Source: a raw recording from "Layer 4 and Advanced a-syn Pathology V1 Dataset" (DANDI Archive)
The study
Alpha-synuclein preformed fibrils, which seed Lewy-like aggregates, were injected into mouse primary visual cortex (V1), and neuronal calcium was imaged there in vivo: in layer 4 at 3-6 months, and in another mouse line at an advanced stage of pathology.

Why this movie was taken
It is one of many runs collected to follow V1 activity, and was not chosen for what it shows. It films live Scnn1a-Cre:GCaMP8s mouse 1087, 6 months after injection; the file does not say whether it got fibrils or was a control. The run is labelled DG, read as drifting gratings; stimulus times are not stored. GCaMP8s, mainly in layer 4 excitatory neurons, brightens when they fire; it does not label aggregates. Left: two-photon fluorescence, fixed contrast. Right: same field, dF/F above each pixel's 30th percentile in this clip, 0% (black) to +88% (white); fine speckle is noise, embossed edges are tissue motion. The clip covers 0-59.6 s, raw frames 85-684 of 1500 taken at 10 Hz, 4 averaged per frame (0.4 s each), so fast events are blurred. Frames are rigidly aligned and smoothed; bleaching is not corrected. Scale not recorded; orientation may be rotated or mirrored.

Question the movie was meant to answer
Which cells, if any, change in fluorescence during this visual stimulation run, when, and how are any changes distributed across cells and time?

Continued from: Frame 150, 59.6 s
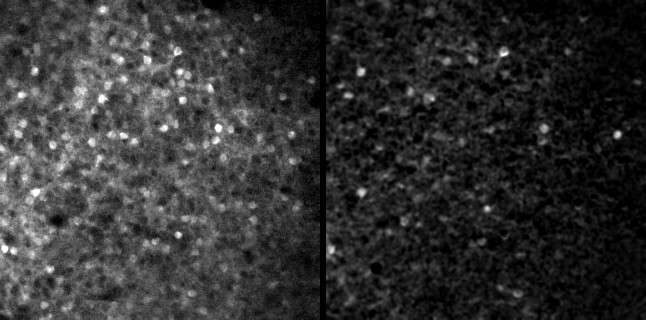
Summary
Layer 4 excitatory neurons receive visual thalamic drive, amplify it through recurrent connections and are kept selective by inhibition. Spiking lets calcium in, GCaMP8s brightens, and clearance dims it. Throughout this minute, typically fewer than ten of more than 300 visible cells were clearly raised at once. The starting set faded one by one by about 4 s. An upper-right neuron then stayed high from 5.2 to about 9 s, probably through repeated spiking, as others joined separately (7.6 s). Activity nearly lapsed around 13 s. A left-edge trio jumped together at 14.4 s, and scattered cells rose at 16.4 s. One upper-left neuron stayed high until 18.8 s and returned at 20.8 s, when the largest recruitment began; about 20 cells were raised at 21.6–22.4 s, including a mid-left pair. A quiet spell followed at 26.4 s, then local co-activations at 31.2 and 42.8 s and right-weighted activity at 50.4–51.6 s. One lower-edge neuron rose about every 4 s throughout. Tissue displacement at 0.0, 4.0–4.8, 14.0 and 58.4–59.6 s mimicked or hid some changes. Other field-wide rises and dips (7.6, 28.8, 54–58 s) were shared by cells and neuropil in a stable plane.

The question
The movie answers partly. Individual layer 4 neurons clearly change: compact bodies rise in both raw fluorescence and dF/F at 7.6, 16.4, 20.8–22.4 and 36.4 s, then fade over about one to several seconds. Active cells are scattered among quiet neighbours, with occasional local groups (14.4, 22.4, 42.8 s). Membership changes continually. The coincidence at 20.8–22.4 s exceeds what independently timed cells would give, yet most cells stay quiet. A lower-edge neuron peaks at 4.4, 8.4, 12.8, 20.0, 24.8, 28.4, 32.4, 36.4, 40.0, 48.8, 52.0 and 56.8 s, with only weak rises in the cycles near 16.8 and 44.8 s: a 4.0 s rhythm. The population as a whole shows no matching rhythm in its burst onsets. Without stimulus times, the rhythm suggests but does not prove a grating cycle, and most bursts cannot be separated from spontaneous activity. Diffuse signal sometimes rises regionally (right at 24.8 s, left at 42.8–44.0 s), probably neuropil. With treatment unknown and aggregates unlabelled, the movie says nothing about alpha-synuclein effects.

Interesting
1. One neuron keeps a 4.0 s beat for the whole minute. Average cell power also peaks near 4 s here and in another grating run of this mouse, but hardly in its spontaneous run four months after injection. I am confident of the rhythm and moderately sure it is stimulus-driven; why its size varies is open. Direction changes between cycles could do it. Stimulus times and tuning curves would decide.

2. Neighbours sometimes fire together, then separate (14.4, 22.4, 42.8 s), and one touching lower-left pair does so twice (42.8 and 55.6 s). They may share thalamic or recurrent input; mouse V1 tuning is weakly clustered locally (PMC4974656). I am moderately sure of the co-activation, but not its cause. Longer recordings with shuffled cell positions would test whether clustering exceeds chance.

3. A lower-left neuron, very bright early, loses at least 40% of its signal from about 50 s while neighbouring bodies hold steady. Prolonged high calcium probably subsided; a small depth change affecting only this cell is less likely. My confidence is moderate. Volumetric imaging with a calcium-independent red marker would decide; post-mortem phosphorylated alpha-synuclein staining could test a link to pathology.

